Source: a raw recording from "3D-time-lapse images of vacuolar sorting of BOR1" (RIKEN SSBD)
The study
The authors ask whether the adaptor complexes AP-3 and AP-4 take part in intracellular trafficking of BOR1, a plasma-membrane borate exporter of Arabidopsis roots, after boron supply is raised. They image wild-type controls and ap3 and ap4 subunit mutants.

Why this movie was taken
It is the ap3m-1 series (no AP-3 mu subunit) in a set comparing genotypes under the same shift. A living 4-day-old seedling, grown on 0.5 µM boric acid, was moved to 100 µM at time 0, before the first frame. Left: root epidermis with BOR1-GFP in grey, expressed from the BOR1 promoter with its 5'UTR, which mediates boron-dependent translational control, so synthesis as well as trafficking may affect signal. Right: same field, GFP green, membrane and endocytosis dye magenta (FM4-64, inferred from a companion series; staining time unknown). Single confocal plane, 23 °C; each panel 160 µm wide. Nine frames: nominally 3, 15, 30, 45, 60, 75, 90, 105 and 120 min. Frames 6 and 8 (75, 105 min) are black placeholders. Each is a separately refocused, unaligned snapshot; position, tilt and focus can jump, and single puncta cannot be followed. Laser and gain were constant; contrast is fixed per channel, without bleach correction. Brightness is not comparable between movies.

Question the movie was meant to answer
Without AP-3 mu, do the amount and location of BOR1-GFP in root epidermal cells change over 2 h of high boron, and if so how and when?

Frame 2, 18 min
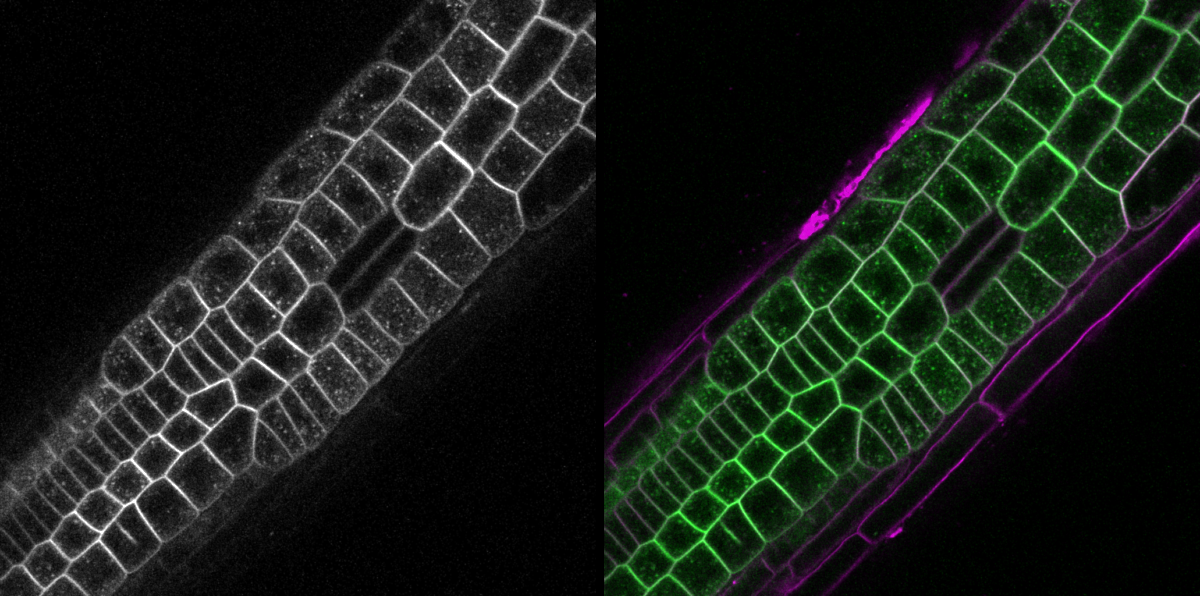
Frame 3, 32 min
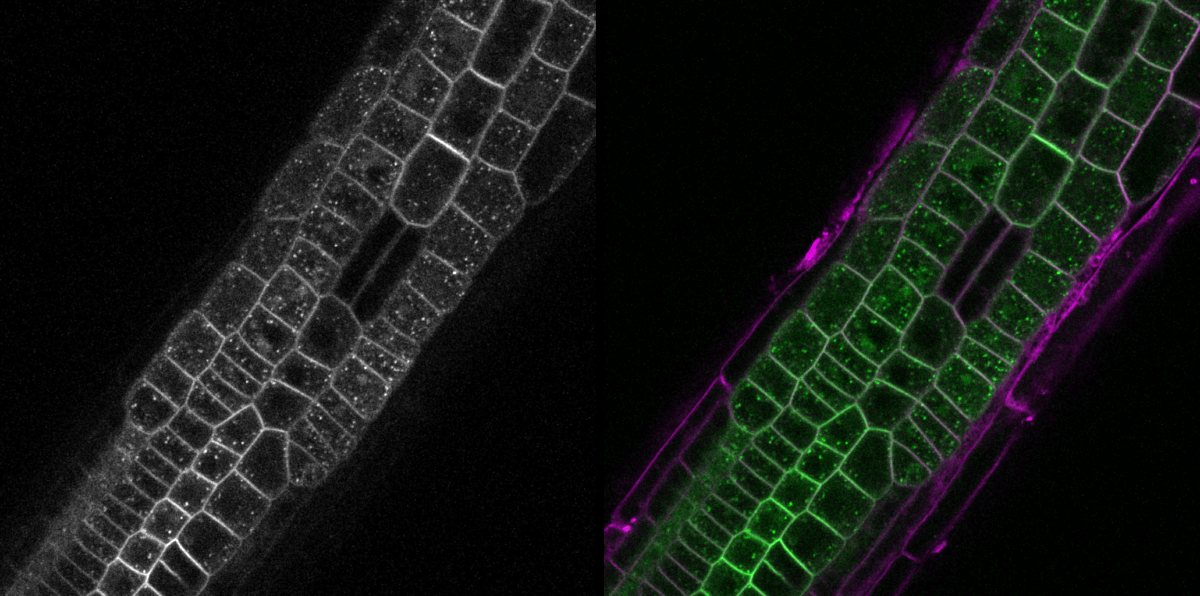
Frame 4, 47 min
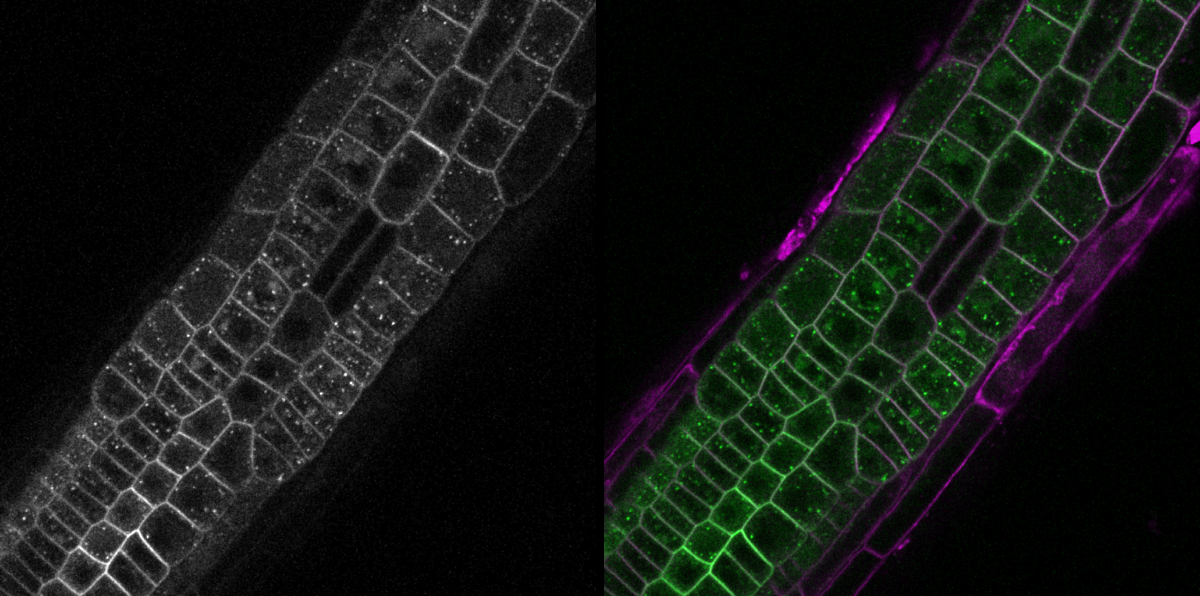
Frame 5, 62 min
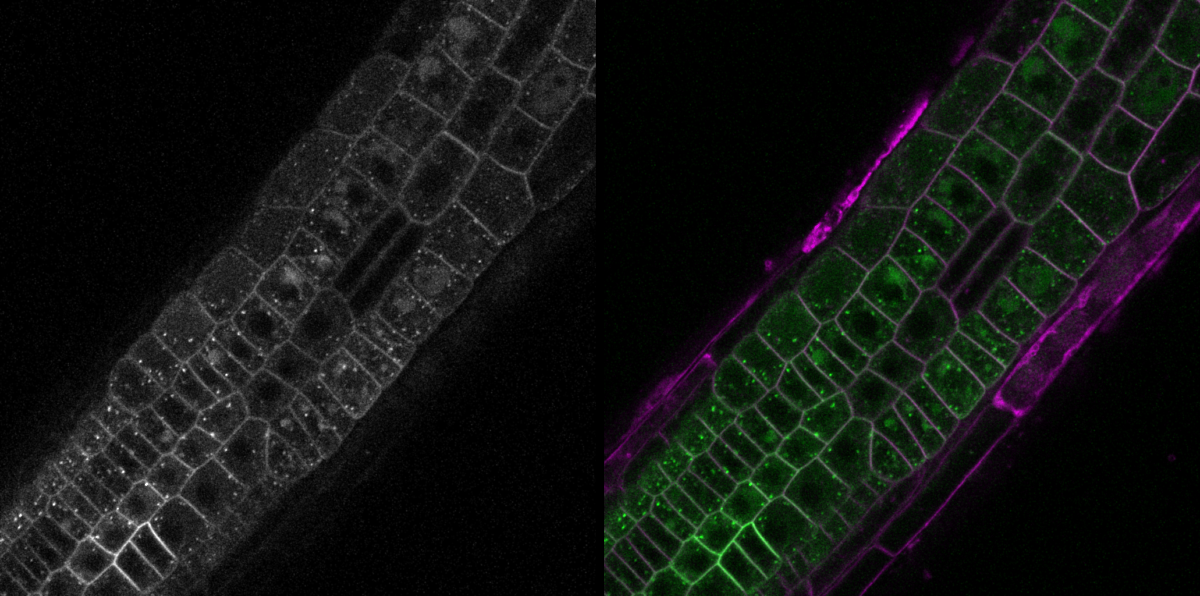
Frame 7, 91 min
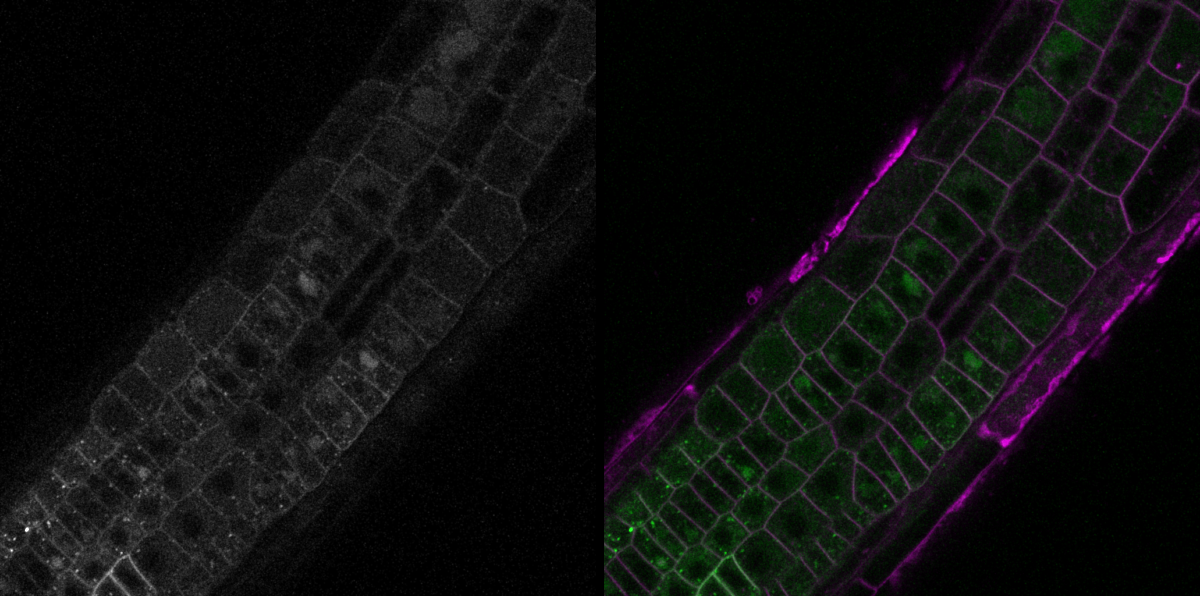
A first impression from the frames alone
A newly divided cell keeps BOR1 on its membranes and forms few puncta. The cell plate is incomplete at 15 and 30 min and spans the cell by 45 min. The daughters then keep the brightest parallel walls in the region at 60 and 90 min while their interiors stay nearly free of puncta, although neighbours of the same age are full of them. The wall still in the field dims by 120 min. Endocytosis may be lowered around division, or secretion to the plate may resupply BOR1. The division is seen and the causal link is inference from one cell.

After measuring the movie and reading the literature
Some dividing root cells clear BOR1 late
When boron becomes plentiful, root cells strip a boron transporter off their surface, but two cells followed through division, one in each of two mutant roots, kept their older membranes brighter for about an hour than equally bright neighbouring walls; three further divisions, one in a normal root, agree only in part.

What could not be tested comes first: protein synthesis was not blocked, there are no z-stacks, wall placement was not blind, and the source paper was not found. The cause of what follows is therefore open.

Arabidopsis root cells remove the borate exporter BOR1 from their surface when boron becomes plentiful. The first reader saw one dividing cell lag in an AP-3 mutant root. The pixels support this. The cell has no plate at 3 min, an incomplete one at 15 and 30 min and a full cross-wall by 45 min. From 15 to 60 min its pre-existing end walls keep 83-91% of their BOR1-GFP, while the next wall in the file, equally bright at the start, keeps 42% and others 48-63%. The dye stays flat on the two matched walls. The new plate itself fades. The daughters hold fewer bright puncta than pooled neighbours (1 in 155 against 21 in 467 square micrometres), but the large cell above is barely richer.

The best repeat is in ap4b-2. One cell with a floating plate at 3 min keeps 78-79% of its end-wall signal at 60 min, against 39% in start-matched walls, and has 1 bright punctum in 351 square micrometres against 36 in 1010. Puncta then appear at 90 min, as a delay would predict. Yet the dimmer wall below it keeps 67%, its GFP/dye does not change, and by 90 min the advantage remains only over the brighter-starting walls.

Three further divisions agree in part. In ap4b-2 one plate, built about an hour into high boron, is brighter than its flanks and still bright at 120 min, so BOR1 still reaches it; but an old flanking wall of that cell is not retained to 60 or 90 min. A second plate stays level from 60 to 120 min. In the single wild-type division the plate and one old wall stay bright, but one of two neighbouring-file control walls nearly matches at 60 min. Dim walls keep high ratios even where no division was seen, so plate ratios alone are weak. Two movies hold no trackable division.

Clear old-wall retention is thus 2 of 5 divisions, and reduced puncta 2 of 2 counted. Single-plane imaging merges the two membranes of each wall and can miss puncta, but no projection or averaging was involved that could split equally bright walls twofold.

The nearest paper opened, on BOR1 in tobacco cells (PMC3954168), shows bright division walls and borate-driven loss, but does not follow dividing cells during it. I found no report of delayed BOR1 loss around division; the search was small. This justifies a planned test, not a conclusion.

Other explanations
1. Resupply to the membrane with normal endocytosis: about 25% as main cause. For: P5 is built bright an hour into high boron. T0 is shared with a non-dividing cell yet keeps about 80%; equal halves would mean the dividing side kept >=100% (inference, equal sharing unproven). Against: few puncta in two cells.
2. Reduced endocytosis, no resupply: about 25%. For: scarce puncta, late appearance in ap4b-2. Against: P5.
3. Dim or young walls have flatter ratios (haze floor): about 30% for plates and dim walls, about 5% for the start-matched T0 walls. For: dim walls not seen dividing also keep high ratios (frame 5/2: Pold 1.07, Wb 0.84, WT R2 0.83, B1 0.67). So plate ratios are weak evidence; P5's absolute brightness is not explained this way.
4. Cell-to-cell heterogeneity unrelated to division: about 20%. For: Figure3D_WT has persistent bright cells with no division seen, and only 2 of 5 divisions are clear for old walls. Against: those bright cells have many visible puncta.
5. Puncta outside the plane: about 20% for the puncta part. Low counts persist in three refocused frames in ap4b-2, two here; does not explain walls.
6. Focus, bleaching or saturation: about 5%. In ap4b-2 dye itself falls more on T1 (0.71) and T2 (0.75) than T0 (0.85), so focus accounts for some of the gap; GFP/dye still goes 4.6->4.3 on T0, 4.2->2.3 on T1, 4.6->2.4 on T2. Saturation in the main movie is <=0.1% of pixels from frame 2; not measured in the others.
7. Data handling: single planes, no projection or averaging. Smoothing, downsampling and 8-bit contrast could hide dim puncta, but in all cells alike. Two abutting membranes merge into one line. The excerpt cannot create a twofold split between start-matched walls.

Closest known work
Nearest opened: PMC3954168 (passages). In BY-2 cells BOR1-GFP is about 5-fold enriched on walls between cells, similarly on older and newer division walls, and is lost after borate. Same protein and response; does not follow dividing cells during the loss. It shows that bright division walls alone can be ordinary polarity. What is left as new: slower loss from pre-existing walls during division, in two cells.

PMC1087477 (opened, passages): endocytic vesicles gather at the division plane in preprophase in BY-2 and form a belt that persists to the spindle stage. The passages read speak of continuing endocytosis, which partly argues against a full stop in plants.

PMC8136889 (opened; no match for division words): boron-triggered BOR1 ubiquitination and vacuolar degradation, the ordinary process.

PMC3924242 (abstract only): mitotic shutdown of clathrin endocytosis in mammalian cells; same idea, other kingdom and stage.

PMC10355833 (abstract only): PI(4,5)P2 patterning as the plate gains plasma-membrane identity; a possible mechanism only.

From memory, leads only: Dhonukshe 2006, Reichardt 2007, Boutte 2010.

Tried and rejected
- First low-threshold spot count included the plate; redone with the plate excluded at four thresholds.
- Main frames 3 and 7 not used for puncta (cell cut off). Puncta were not counted in P3, P5 or the WT division, only looked at.
- WT frame 9 wall identities ambiguous, dropped. WT dye near zero with changed gain, so WT GFP/dye not used. WT control R1 doubles from frame 1 to 2, so WT is weak.
- ap4m-4: bright plate at the bottom of frame 1 leaves the field.
- Wall Pold in ap4b-2 keeps 1.07 and 0.89, but its division was not seen; not counted.
- Dye control first failed on a syntax error, repeated in a check.
- The first version's claims of retention across the whole surface, and of independence from AP-3 and AP-4, are withdrawn as wider than the counts.
- No tool calls remained for blind re-measurement.

